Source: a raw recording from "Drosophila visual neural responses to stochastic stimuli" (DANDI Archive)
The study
The authors changed ion channel expression in single cell types of the fly's motion-detection circuit, in the optic lobe, to ask how the timing of inputs to the direction-selective T4 and T5 cells relates to the speed tuning of motion detection. T4 (light edges) receives excitation from Mi1 and Tm3 and inhibition from Mi4 and CT1.

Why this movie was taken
It is one of many recordings of Mi1 axons, from control flies and from flies expressing NaChBac or overexpressing slowpoke in Mi1, made to compare response dynamics. This is a living female control fly with no manipulation listed. Mi1 axons carry GCaMP6f, which brightens as calcium rises. One fluorescence panel, 930 nm excitation. The session used visual stimuli, but what was shown during this clip, and when, is not stored. The clip is the first 780 of 11577 raw frames, 4 averaged per frame (195 frames, 0 to 59.69 s, assuming the stated 13 Hz; a series header says 3 Hz, taken to be an error). Scale not recorded; the view may be rotated or mirrored. Stored frames appear already motion-corrected: black margins and jumps can be artefacts, and 49 raw frames were moved back. Fixed contrast, 1 px smoothing, no bleaching correction. Horizontal stripes or uniform flicker are probably stray stimulus light. The clip was not chosen for its content and may be uneventful.

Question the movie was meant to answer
Does calcium signal in control Mi1 axons change over time during the visual session, and if so where, when and how fast?

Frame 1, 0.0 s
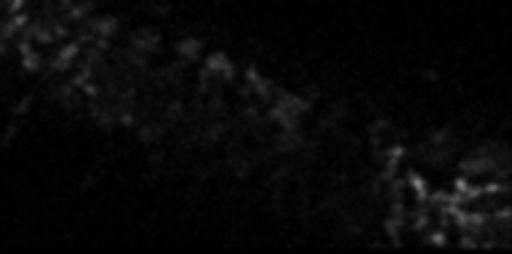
Mi1 neurons repeat once per column across the medulla, so together they form a map of visual space. Each receives input in the outer medulla and sends an axon to layers M9/10, where it excites T4 dendrites, probably with acetylcholine (PMC5435463). From other work, a light increment reduces glutamate release from L1, which relieves chloride inhibition and lets Mi1 depolarise; glutamate-gated GluClα and GABA-gated Rdl channels both contribute, and removing GluClα from single cell types does not abolish their responses to light (PMC6845231). Calcium then enters the terminals through voltage-gated channels. Mi1 responds quickly and transiently compared with Mi4, a timing difference that T4 can use to detect direction. NaChBac adds a voltage-gated sodium conductance and slowpoke a calcium-activated potassium conductance, so either could reshape this time course; the present control axons provide the unmanipulated reference.

Here the Mi1 arbors carry low, uneven GCaMP6f signal. A band of separate, dim patches is probably a row of columnar terminals, while the brighter beaded, branching processes at the other end may be another Mi1 layer, further columns or obliquely cut neurites, possibly with some autofluorescence. Brighter spots could mean more calcium, but also more indicator or membrane in focus, so this frame cannot separate rest from response. The test is whether individual terminals rise and decay over the next seconds, alone or together.

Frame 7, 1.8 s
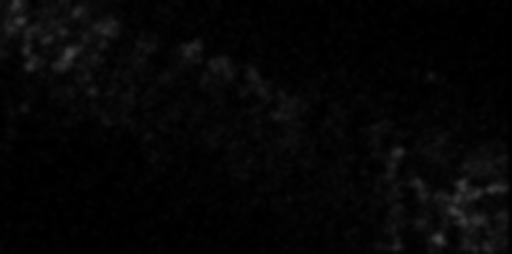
The Mi1 arbors complete one shared calcium transient and return toward rest. GCaMP6f rises almost everywhere within one 0.3 s sampling step, in the columnar terminals, the outermost far terminals and the branching processes at the opposite end, then fades over the next second or so to below its starting level. Only the thick process at the edge barely responds. The first frame was therefore probably not rest, but perhaps already on the rise.

Columns spread along the retinotopic map rising together suggest a common drive, such as a wide light increment, though the stimulus is unknown. The likely sequence is depolarisation opening voltage-gated calcium channels, then channel closure, buffering and extrusion; the indicator's own decay lengthens the visible tail.

The columns differ in how long they hold calcium. Nearly all are brightest at 0.3 s, but by 0.6 s the branching processes and some mid-band terminals have lost a third or more of their signal, while the far terminals and the second mid-band terminal stay within about a tenth of theirs. Such unequal decay weakens a uniform gain or stray-light explanation, although tissue motion through focus could contribute. Since the branching processes respond too, autofluorescence cannot account for most of their signal.

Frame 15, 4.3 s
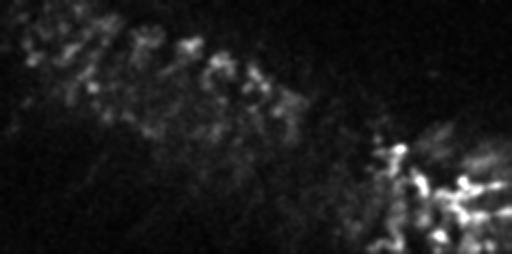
The Mi1 arbors sit near a low calcium baseline for about 1.5 s, then answer what is probably a light flash with a second shared transient, larger than the first in the branching processes. GCaMP6f stays dim until 3.4 s, so this is a better estimate of rest than the opening frame. From about 4.2 s the tissue outside the arbors also steps up evenly, as stray stimulus light would. Calcium rises in that same 0.3 s step, so light onset is the likely trigger, as expected of an ON neuron.

At 4.0 s, in the sample that catches the onset, the branching processes look brighter than the columnar terminals. Both have made only about a fifth of their eventual rise, so no region leads; the brighter neurites simply become visible sooner. By 4.3 s both are bright, and a second row of beads stands out beneath the terminal band. The outermost far terminals do not rise at all, although they took part in the first transient.

Fast depolarisation and calcium-channel opening fit the steep rise. The onset comes 4.0 s after the first, which suggests repeated visual drive, although the opening transient was brief and came without a comparable step in stray light.

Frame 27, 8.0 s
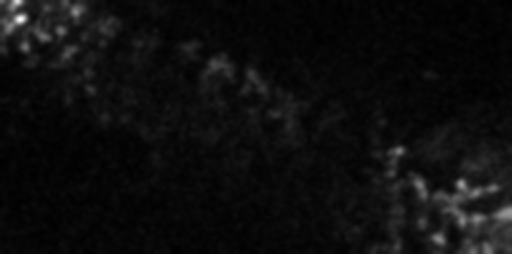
The Mi1 arbors clear the second calcium transient at different speeds, then the far terminals respond on their own after the light ends. The columnar terminals are near baseline by 5.5 s although the stray light persists until about 6.1 s, so their response to maintained light is transient, as Mi1 is known to be. The round bead still keeps about half its rise at 5.8 s. The thick process falls to 5.2 s, then recovers its first peak by 5.8 s. Passive clearance cannot produce a rebound, so calcium probably enters it again during the light. Once the light ends, the branching processes lose most of their signal by 6.8 s.

At 6.8 s, about 0.6 s after the light has gone, the terminals farthest from the branching processes brighten alone, and they strengthen by 7.4 s. They failed to rise at light onset, so these columns seem to have the opposite timing. They may see a part of the stimulus that brightens when the rest darkens, or be released from surround inhibition; this is a guess. Their brightness shows that too little indicator was not the reason for their earlier silence.

By 8.0 s more of that cluster, the other columns and the branching processes begin to rise as the stray light returns, so this is a new flash response.

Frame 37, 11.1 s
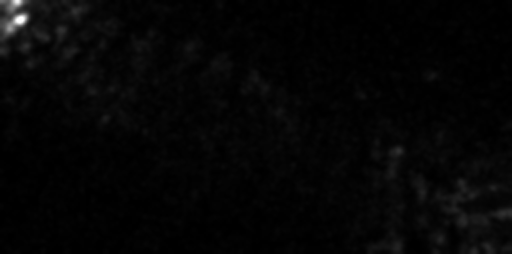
The Mi1 population completes its third calcium transient, driven by a second 2 s flash from about 8.2 to 10.2 s, and the far terminals then respond to its end. By 8.6 s activity covers nearly the whole map, including the second row of beads. The far cluster and the first mid-band terminal fade most of the way by 9.5 s while the light is still on.

Several columns then brighten again within the same flash: the fourth mid-band terminal by 9.2 s, the second by 9.5 s, and the uppermost bead and thick process by 9.8 s. Their calcium had clearly dipped, so renewed entry is more likely than slow clearance, the question left open after the second transient. The stimulus may carry local structure, or feedback within the circuit may release these columns again.

The branching processes lose most of their GCaMP6f signal between 10.2 and 10.8 s, just as the stray light disappears. Light-off probably ends the drive by restoring L1 glutamate release and chloride inhibition. The outermost far terminals begin rising by 10.8 s and are strongly lit at 11.1 s while neighbouring columns stay dim. This again comes about 0.6 s after light-off, so their opposite timing repeats, which supports column-specific input over a global gain change.

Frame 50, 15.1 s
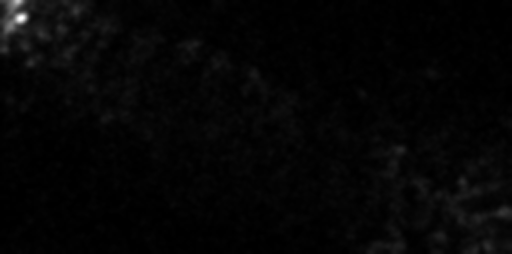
The Mi1 population runs a fourth calcium response to a third 2 s flash, from about 12.2 to 14.2 s, and the far terminals light up again after it. The outermost far terminals, already active at 11.1 s, are joined weakly by close neighbours at 11.7 s. By 12.3 s nearly the whole map is bright, including the branching processes, while the outermost terminals are already falling. The close far neighbours are mostly dim by 13.8 s although the light continues, so their response is transient.

Other columns do not simply plateau. The uppermost bead halves by 13.2 s and partly recovers by 13.8 s, the thick process recovers fully by 13.5 s, and the second mid-band terminal climbs from 12.9 s to a second peak at 13.8 s. Calcium must therefore enter them again during the light. All drop together when the light ends and are near baseline by 15.1 s.

The outermost terminals start to rise at 14.5 s, about 0.4 s after light-off. Their repeated starts after 6.1, 10.2 and 14.2 s fit a response to the end of the flash better than an early start to the next one. A broad bright region sweeping across the map is thus unnecessary to explain them.

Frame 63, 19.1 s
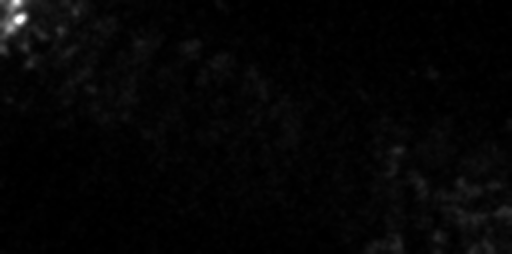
The Mi1 population runs its fifth calcium response, to a flash from about 16.2 to 18.2 s, and ends almost where it began, with the same outermost far terminals lit alone. Their close neighbours strengthen at 15.7 s, and by 16.3 s nearly all columns and the branching processes are bright. The return of this pattern after 4.0 s, locked to stray stimulus light, makes spontaneous activity very unlikely.

During the maintained light, columns lose calcium at different rates. The far cluster is fading by 17.2 s, and one mid-band terminal dims before brighter neighbours on both sides, so neighbouring columns differ in how transient they are. The fourth terminal rebrightens by 17.5 s and the thick process by 17.8 s. The brain shifts slightly at that time, but following the thick process as it moves still shows a clear rise.

What remains falls as the light ends, and most is gone by 18.5 s, probably because L1 glutamate inhibition returns. Shutdown is therefore not a wave: some columns adapt early, and the rest are switched off together. The outermost terminals relight at 18.5 s, 0.3 to 0.4 s after light-off.

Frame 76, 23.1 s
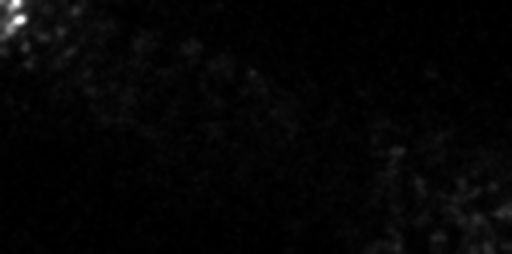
The Mi1 population runs its sixth calcium response, to a flash from about 20.2 to 22.2 s, and returns after 4.0 s to the outermost far terminals lit alone. Nearly the whole map is bright by 20.3 s, and the far cluster is almost dark by 21.8 s with the light still on. Two mid-band terminals and the branching processes hold calcium, then lose most of it by 22.5 s, just after light-off. Peaks in most columns are only about 10 to 25% below those at 8.6 s, so the drive and the Mi1 response are fairly stable.

The late rebound returns, and it is staggered. GCaMP6f dips at 20.9 s; the uppermost bead and the fourth mid-band terminal recover by 21.2 s, whereas the thick process, the round bead and the second mid-band terminal peak at 21.8 s. The slanted process keeps fading. Passive clearance cannot produce a rebound, so calcium probably enters those processes again. The brain shifts a little from 21.5 s, which could add to the later rises but not to the first. One input at light onset, nearly synchronous across columns, and a later one arriving locally would explain the pattern; this remains a guess because the image shown during the flash is unknown.

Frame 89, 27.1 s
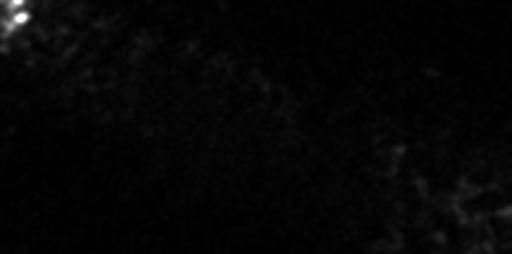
The Mi1 population runs its seventh calcium response, to a flash from about 24.2 to 26.2 s, again returning after 4.0 s to the outermost far terminals lit alone. Nearly the whole map is bright by 24.3 s, and the far cluster is fading by 25.2 s while mid-band terminals and the branching processes hold calcium.

The late rebound also recurs in the same order: the uppermost bead and fourth mid-band terminal recover by 25.2 s, then the thick process climbs from 25.2 to 25.8 s. The round bead changes little, and the slanted process beside them keeps dimming. The brain is displaced from 24.9 to 25.5 s, and movement could itself be locked to the stimulus, so focus may exaggerate these changes. A second, local input that reopens calcium channels in some Mi1 neurons remains the better guess, because earlier rebounds came without such a shift.

The branching processes lose most GCaMP6f signal by 26.5 s, just after light-off, roughly halving in the last 0.3 s step. GCaMP6 indicators release calcium at about 1 to 5 per second at 20 °C (PMC5138832), so Mi1 calcium may fall faster than it appears, limiting how finely this control can reveal channel-dependent timing.

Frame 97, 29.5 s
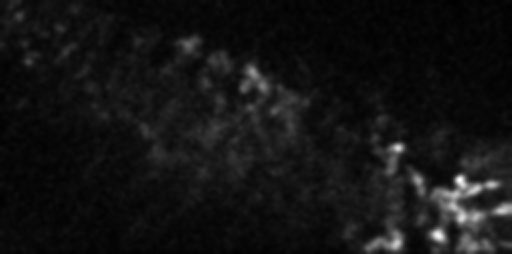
The Mi1 population runs its eighth calcium response, again 4.0 s after the last, as the stray light returns at about 28.2 s. The branching processes reach their minimum at 27.4 s, brighten weakly by 28.0 s, then surge with almost the whole map by 28.3 s.

The outermost far terminals, lit in the dark interval, lose calcium by 28.6 s while most other columns are near peak. These opposite changes argue against a global light or gain change as the source of the signal, and fit columns whose drive ends, or which are inhibited, when the light comes on. By 29.5 s the far cluster is mostly dim under maintained light, but a few mid-band terminals and the branching processes stay active.

The late rebound returns at the same phase: between 29.2 and 29.5 s the slanted process, the round bead and the fourth mid-band terminal brighten, the uppermost bead stays level and the branched cluster fades slightly. The slanted process dimmed at this point last cycle, so the rebound's membership varies. Renewed local calcium entry remains plausible, but the change is small and stimulus-locked movement through focus is still possible.

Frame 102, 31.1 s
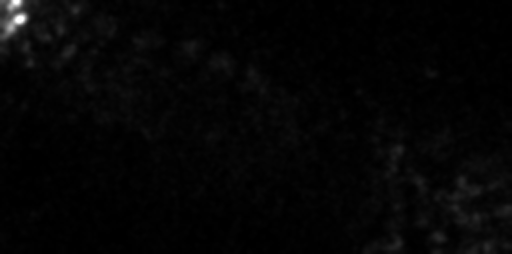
The Mi1 population shuts down its eighth calcium response as the flash ends, and the far edge lights up in the dark that follows. The branching processes hold GCaMP6f to 29.8 s and dim by 30.2 s, the first sample without stray light. The steepest loss then comes by 30.5 s, in one sampling step, and they are near baseline at 31.1 s. The last active mid-band terminals drop in that same step. The uppermost bead holds its calcium to 30.2 s while the branched cluster beside it fades, then falls too, so its input or its clearance probably runs slightly later.

The outermost far terminals begin brightening at 30.5 s, about 0.4 s after light-off, and are strongly lit by 30.8 s. Light-off thus withdraws drive from most columns, probably by restoring L1 glutamate inhibition, and excites the edge columns after a delay. Those columns may view a different part of the stimulus or rebound from surround inhibition; the movie cannot tell which.

The remaining columns end almost together because one event ends them. Far and first mid-band columns had already faded during the light, which reflects stronger adaptation rather than a travelling dark edge.

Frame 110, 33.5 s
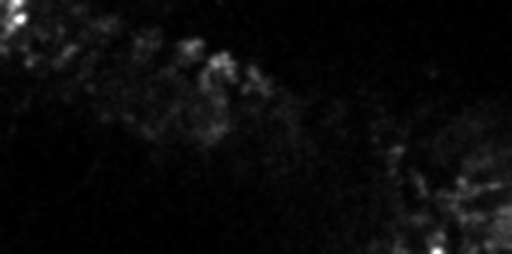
The Mi1 population breaks its 4 s routine because the next flash does not come. Stray light should return near 32.2 s, but the tissue outside the arbors stays dark, and the broad surge shrinks to a weak rise. The stimulus has therefore changed, which explains the missing surge without any weakening of the fly. The outermost far terminals, which normally darken once the light returns, stay strongly lit at 33.5 s. That supports the idea that light onset ends their response, and argues against simple rundown or a uniform loss of gain.

Activity now passes between neighbouring mid-band columns. The terminal nearest the far cluster peaks around 32.6 s and fades, the next brightens by 33.2 s, and the third is strongest at 33.5 s. This fits a moving bright feature, though the terminal beyond them rises along with the third, and the responses are weaker than those to flashes. Beads beneath the third terminal rise with it, as expected if they are another layer of the same Mi1 column. In the branching processes, one bead brightens strongly while most stay modest, so drive is local there too.

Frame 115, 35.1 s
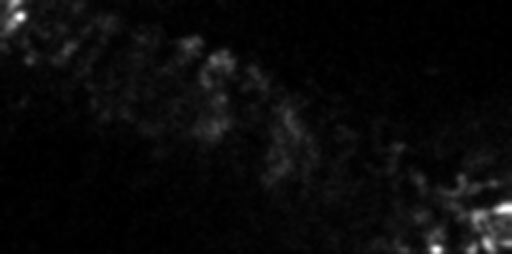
The Mi1 population keeps passing calcium from column to column instead of surging together. The third mid-band terminal fades slowly, the next one is strongest near 33.8 s and dims by 34.5 s, and a dim group beyond it, toward the branching processes, appears by 34.2 s and stays lit to 35.1 s. The order continues in the same direction, strengthening the case for a dim or slow bright feature moving across the retinotopic map, although 0.3 s sampling gives only rough timing. The second terminal starts to brighten again by 34.8 s, so more than one feature may be present.

The thick process surges at 33.8 to 34.2 s and stays high, nearly as bright as during a flash, while the branched cluster rises only modestly to 34.5 s and the uppermost bead brightens briefly and falls by 34.8 s. So Mi1 can still respond strongly where it is driven. Because this surge coincides with the mid-band progression, and the far terminals stay lit throughout, one narrow bar is not enough.

Beads beneath the third terminal hold calcium as it fades, so my assignment to the same column is less certain.

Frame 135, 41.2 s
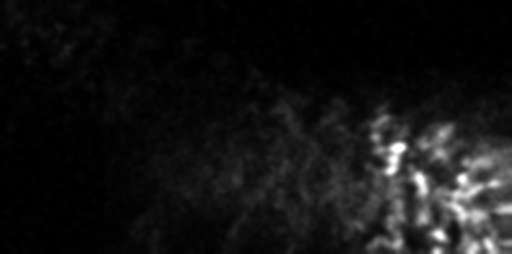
The Mi1 population settles to low calcium, gives a slow, widely shared response, then switches to a strong local one, all without the stray light of the earlier flashes. The second mid-band terminal peaks again near 35.7 s. The outermost far terminals, never met by another flash, lose their calcium gradually and are mostly dim by 37.2 s. The branching processes then build from 38.2 to 39.7 s, far more gradually than the earlier surges, while mid-band terminals rise only modestly. Most fall by 40.3 s, but the thick process stays bright. The slow rise suggests gradually increasing drive.

At 40.6 s the round bead and branched cluster surge again, but the uppermost bead stays dim; it jumps in one step at 40.9 s. By 41.2 s that bead, the beads beneath it and the slanted process are very bright, while the thick process has dimmed and the terminal band is nearly dark. Activity therefore moves from the branched cluster toward the mid-band, opposite to the earlier progression, as a bright feature crossing the map in reverse could produce. The brain is partly displaced at 41.2 s, but the bead's jump and the dark band both precede that. Faint arbors just ahead are also rising, possibly the next columns or out-of-focus signal.

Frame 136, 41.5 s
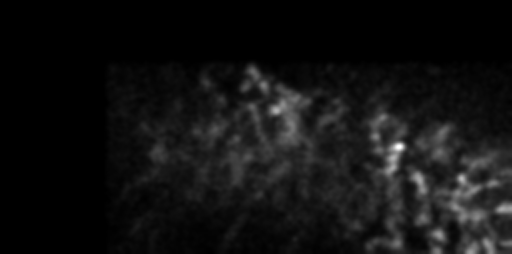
The Mi1 population probably passes its local calcium response on to the next columns, continuing away from the branching processes. In one 0.3 s step the mid-band terminals and the arbors beneath them, faint at 41.2 s, brighten clearly. The slanted process, round bead, branched cluster and lower beads lose about 40% of their GCaMP6f signal. The uppermost bead, nearest the mid-band in this group, loses about a third and remains the brightest of them, while the thick process at the opposite edge loses only a quarter. This supports my guess that the faint arbors ahead were the next columns, as a moving bright feature would produce.

The evidence is weaker than usual because the broad new empty margins mean this frame was moved far to realign it, so the brain probably lurched. The branching processes keep their outlines and positions, making gross misalignment unlikely, but a small tilt in focus could brighten one end and dim the other. The far terminals are now largely outside the usable view, so they cannot say whether activity is heading their way.

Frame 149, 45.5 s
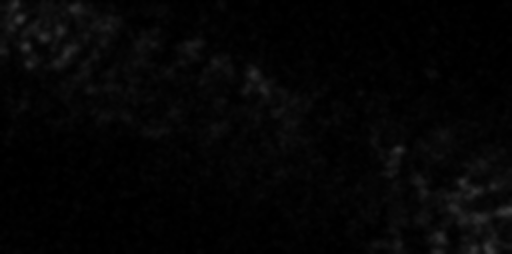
The Mi1 population carries the local calcium response through the mid-band, gives a second response confined to the branching processes, then settles to low calcium. The group nearest the branching processes peaks at 41.5 s, the fourth terminal at 41.8 s, the second and third at 42.2 s, and the first, nearest the far cluster, at 42.5 s; by 42.8 s all are falling. Taken with the earlier peaks, onset follows position along the arbors almost linearly from the branched cluster to the first terminal in about 1.6 s. Such an even order fits a bright feature moving at constant speed, and suggests that the branching processes belong to further columns of the same retinotopic row rather than to another layer. The shift continues after the field has returned to its usual position, so a focus tilt explains less. The outermost far terminals show no peak in any sample from 42.5 s, so the response seems to stop short of them.

The second response stays local. The round bead and branched cluster rebrighten by 42.8 s, the thick process peaks at 43.1 to 43.4 s, and all are fading by 43.7 s. The mid-band meanwhile falls near baseline, so this drive is probably separate. By 45.5 s only weak signal remains, suggesting little strong drive rather than lost responsiveness.

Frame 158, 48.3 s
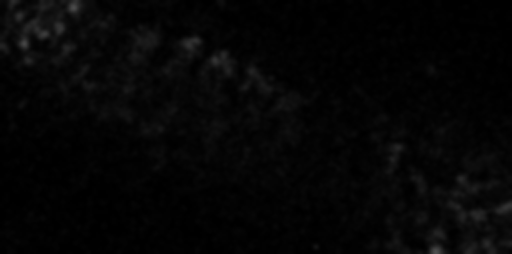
The Mi1 population stays mostly quiet, with one small, column-sized calcium response in the mid-band. GCaMP6f hovers near its minimum through 46.8 s. The third mid-band terminal from the far cluster then brightens slightly by 47.4 s, peaks at 48.0 s and is already falling at 48.3 s. This peak is only about a fifth as large as its response near 42 s. Its neighbour toward the far cluster rises only slightly, and the one on the other side barely changes. Such local change is hard to explain by stray light or a whole-field shift, and suggests weak drive reaching one column, perhaps from a small or low-contrast bright feature, although a change lasting mainly one sample could also be spontaneous or a brief focus change.

The outermost far terminals do not change, and their neighbours gain only marginally by 48.3 s, so there is no sign of a progression toward the far edge. Most branching processes stay dim. The beads beneath the third terminal do not clearly rise with it, further weakening my earlier idea that they belong to the same Mi1 column.

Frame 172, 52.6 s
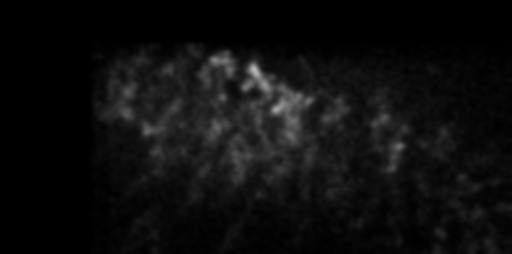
The Mi1 population stays quiet to 49.8 s, rises weakly in many columns, then gives a strong local calcium response that probably moves toward the branching processes. The thick process brightens by 50.5 s and holds at 51.1 s as mid-band terminals rise. By 52.0 s the branching processes have dimmed, while the three mid-band terminals nearest the far cluster and the beads beneath the first two are very bright. The far terminals stay dim, so this is column-specific drive.

By 52.6 s GCaMP6f is strongest in the fourth terminal and the group beyond it, and the uppermost bead is rising, as a bright feature travelling opposite to the 41 to 43 s progression could produce. The brain was displaced at 51.1 and 52.6 s, but this shift also holds between those two frames. Fine arbors beneath the band appear mainly in displaced frames, as at 41.5 s, so I probably underestimated focus change in their brightening then.

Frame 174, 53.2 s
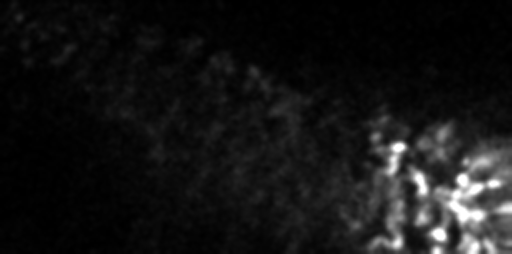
The Mi1 population carries its local calcium response out of the mid-band and into the branching processes, completing the progression that began near 52.0 s. By 52.9 s the mid-band terminals are fading while the uppermost bead has jumped from dim to very bright in one 0.3 s step. By 53.2 s that bead has levelled off, the small arbor beside it is already dimming, and the slanted process and branched cluster have surged. This order is the reverse of the 41 to 43 s progression, as expected if a bright feature crossed the same columns in the opposite direction. From other work, T4 cells could distinguish these sequences by comparing Mi1 with slower inhibitory inputs.

The brain is displaced at 52.6 and 52.9 s and back in place at 53.2 s, so refocusing may exaggerate the branched cluster's surge and the mid-band's final dimming. It explains less of the bead's earlier rise, although the displacement also changes slightly in that step.

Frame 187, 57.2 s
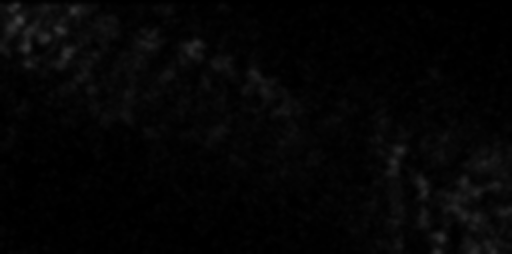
The Mi1 population finishes the local progression and returns to low calcium, while the far edge gives a weak response of its own. The uppermost bead and slanted process lose most of their GCaMP6f signal by 53.8 s, whereas the round bead and branched cluster farther along hold more, then drop by 54.5 s. Shutdown thus runs in the same direction as the rise, as expected if a bright feature left these columns in turn and L1 inhibition probably returned behind it. The falls are close to the indicator's own decay, so calcium entry probably stopped abruptly. The neurites stay in place, making refocusing an unlikely cause of this loss.

The far terminals brighten modestly from 53.8 to 54.5 s as the branching processes fade, again arguing against global dimming; perhaps another feature reaches them. From 55.4 s they keep a little calcium, and one mid-band terminal rises slightly near 56.6 s. This resembles the quiet spell before 49.8 s, probably a period of weak drive.

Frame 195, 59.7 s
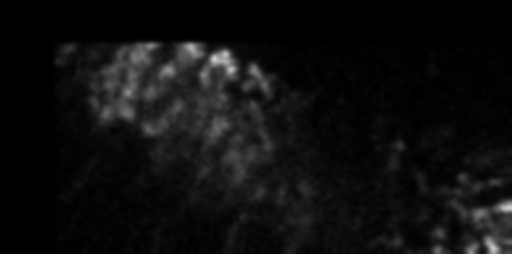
The Mi1 population leaves its quiet state and starts another strong local calcium response. GCaMP6f stays near baseline through 58.8 s, then by 59.4 s the mid-band terminals, the layer beneath them and the thick process are bright, while the uppermost bead and slanted process remain dim. One terminal leads at 59.4 s. By 59.7 s the next two toward the branching processes have brightened, as in the progression that began near 52 s. A bright feature crossing the map in that direction again probably drives them.

The brain is strongly displaced in both bright frames, and by different amounts, so refocusing probably exaggerates the layer beneath the band and could contribute to the apparent shift. The far terminals are partly out of view.

Control Mi1 calcium therefore changes throughout this minute, first in shared 4 s cycles, then mostly in column-by-column responses. Rises often take one or two 0.3 s steps, too coarse to resolve Mi1's true response speed.

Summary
Mi1 neurons repeat column by column, forming a retinotopic map. From other work, a light increment lowers L1 glutamate release; relief of chloride inhibition through GluClα and Rdl channels lets Mi1 depolarise (PMC6845231), calcium enters its terminals and acetylcholine probably excites T4. GCaMP6f reports that calcium.

Here the control Mi1 population gave eight shared responses between 0 and about 30 s, 4.0 s apart. After the brief opening one, each followed a rise in stray stimulus light lasting 2 s (first 4.2 to 6.1 s, last 28.2 to 30.2 s). Nearly the whole map surged within one or two 0.3 s steps, some columns faded during the light, and the rest shut down together when it ended. The outermost far terminals did the opposite, lighting alone within about 0.7 s of each light-off. No flash came near 32 s, and the routine stopped. Calcium then passed between neighbouring columns (33 to 35 s), built slowly (38 to 40 s), and crossed the map away from the branching processes (41 to 43 s) and back toward them (52 to 53 s). Quiet spells separated these responses, and another began at 59.4 s. Flashes, then moving or patterned features, probably explain this; the images shown are unknown.

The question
The movie largely answers this. Control Mi1 calcium clearly changes: far terminals are lit while other columns are near baseline at 15.1 and 31.1 s, all are low at 45.5 s, and mid-band terminals are bright at 59.7 s. Some columns rise as others fall at 28.3 to 28.6 s and 30.5 s, and the stray light itself is a small, even step, so neither it nor gain is the signal. Another control fly shows its last 2 s light period at the same session time, which supports a fixed stimulus. "How fast" is only bounded: flash responses begin within one 0.3 s sample of light onset, and falls approach GCaMP6f decay. Focus shifts weaken 41.2 to 42.2, 50.8 to 53.2 and 59.4 to 59.7 s. Without the stimulus images, finer latency and tuning cannot be measured.

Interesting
First, the thick process responds twice in every flash: an early peak at light onset and a later, local one, for example near 20.3 and 21.8 s. Some mid-band terminals and the uppermost bead also rebound, often at different times. The rebound is real, since several came without brain movement; its cause, local stimulus structure or circuit feedback, is a guess. Aligning faster imaging to the stimulus record and mapping each receptive field would test it.

Second, the far terminals rise after light-off and fall once light returns; after the last flash they stayed lit for about 5 s. They may view another part of the stimulus, or rebound from surround inhibition. The timing is clear, the mechanism a guess. Full-field flashes and isolated spots should separate these.

Third, local responses cross the map in opposite directions near 42 and 52 s, at nearly the same speed, with response time following position almost linearly from the first mid-band terminal through the branching processes. These are probably one retinotopic row swept by a bright feature each way, giving T4 reversed input sequences; Mi1 itself need not be direction-selective. I am fairly sure of the order, though focus shifted. Bars moved both ways, with simultaneous T4 imaging and a structural reference marker, would test it.

